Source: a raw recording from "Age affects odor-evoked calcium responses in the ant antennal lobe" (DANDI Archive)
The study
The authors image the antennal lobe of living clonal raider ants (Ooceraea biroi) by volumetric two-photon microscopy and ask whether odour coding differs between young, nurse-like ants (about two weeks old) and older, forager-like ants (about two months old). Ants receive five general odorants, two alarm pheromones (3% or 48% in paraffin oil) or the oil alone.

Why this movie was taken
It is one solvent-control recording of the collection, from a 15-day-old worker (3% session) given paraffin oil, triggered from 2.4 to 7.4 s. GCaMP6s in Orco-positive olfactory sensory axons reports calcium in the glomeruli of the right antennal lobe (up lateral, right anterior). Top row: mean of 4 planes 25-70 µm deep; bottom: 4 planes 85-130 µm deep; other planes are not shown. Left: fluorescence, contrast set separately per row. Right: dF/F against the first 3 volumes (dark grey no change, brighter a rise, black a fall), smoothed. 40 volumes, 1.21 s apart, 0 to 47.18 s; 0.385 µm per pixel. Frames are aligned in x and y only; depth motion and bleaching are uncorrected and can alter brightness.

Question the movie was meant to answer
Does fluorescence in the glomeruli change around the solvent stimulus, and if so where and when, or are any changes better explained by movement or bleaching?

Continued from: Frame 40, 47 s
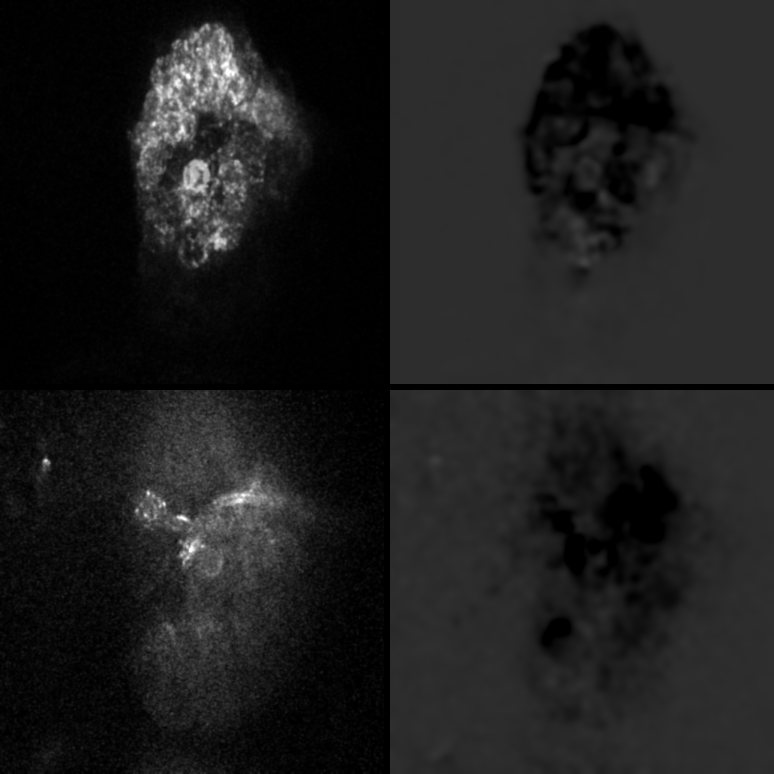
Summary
Orco-positive sensory neurons send their axons from the antenna to glomeruli, where odour-evoked spikes admit calcium into the terminals and raise GCaMP6s fluorescence. The lobe begins with tightly packed shallow glomeruli, many bright-rimmed, around a dim centre, and a few distinct deep ones. Small signal changes at 0-2 s, before or just at the trigger, show that it was already unstable. Mean fluorescence holds at 4 s, then falls from 5 s, reaching about 13% below baseline shallow and 15% deep by 7 s, while outlines change. No glomerulus shows a convincing sensory rise. At 8 s the shallow pattern nearly returns to its starting form but the brightness does not; it falls to 20% below by 15 s, eases to about 15% below at 18-23 s and is 16-22% below from 24 s on. Shallow outlines come close to the start again at 11, 23, 30, 34, 38-39 and 42 s and depart from it between, most of all at 24 s. The deep anterolateral loss persists, and the deep posteromedial glomerulus, despite a near return at 8 s and a small cap at 24 s, ends lost. Movement, probably the ant's own, plus lasting displacement and modest bleaching best fits this.

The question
The movie answers this partly. Fluorescence does change around the solvent: both depths dim from 5 to 7 s, with small medial rises and the posteromedial glomerulus swinging up at 6 s and down at 7 s. The local rises and swings come with altered outlines, reverse within one or two volumes and recur long after the solvent, so movement in depth explains them better than sensory input. The broad dimming is different: it does not reverse. Two odour trials from the same ant lose 17-20% of shallow fluorescence by 15-18 s, and a solvent trial in another ant loses 18% by its end, so such a loss is not special to this solvent trial; but all were stimulated at the same time, so a shared effect of air flow is not excluded. Uniform bleaching cannot be the main cause, because the bright central glomerulus never falls more than about 9%. No sensory activation is detectable. By contrast, 48% isopropanol in another young ant more than doubles deep fluorescence between 5 and 8 s, so a strong response would have been obvious. Weak responses or inhibition could be hidden, unshown planes may differ, and one trial cannot tell whether air flow increased movement.

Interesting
The shallow lobe alternates between similar arrangements, while the deep one also changes slowly and keeps a new arrangement. From 11 to 18 s the medial tip is dark and near baseline in alternate volumes, so the movement may cycle about every 2.4 s or be faster and undersampled. Recurrent gut, muscle or haemolymph-pumping movements could do this; I am fairly confident of the movement, but not of its source. Faster imaging with a calcium-insensitive red marker and simultaneous body video would test it.

Many shallow glomeruli have bright rims, and one central glomerulus stays bright throughout, within about 9% of its start, while its neighbours lose 20-30%. Orco terminals may be concentrated in an outer shell, and that glomerulus may have denser terminals, more indicator or higher resting calcium, or simply extend through enough depth to stay in the sampled planes. The pattern is clear, its cause is not. Staining for Orco axons and synapses, and silencing the antennal nerve while imaging, would separate these.

At 8 s the outlines match the start but the shallow lobe stays about 13% dimmer, and the deep posteromedial glomerulus mostly stays lost from then on. Lasting displacement is most likely for the deep loss; the even shallow dimming could be fast early bleaching, lower resting calcium or prolonged presynaptic inhibition. Depth-registered volumes, no-stimulus trials and GABA-receptor blockers would distinguish them.

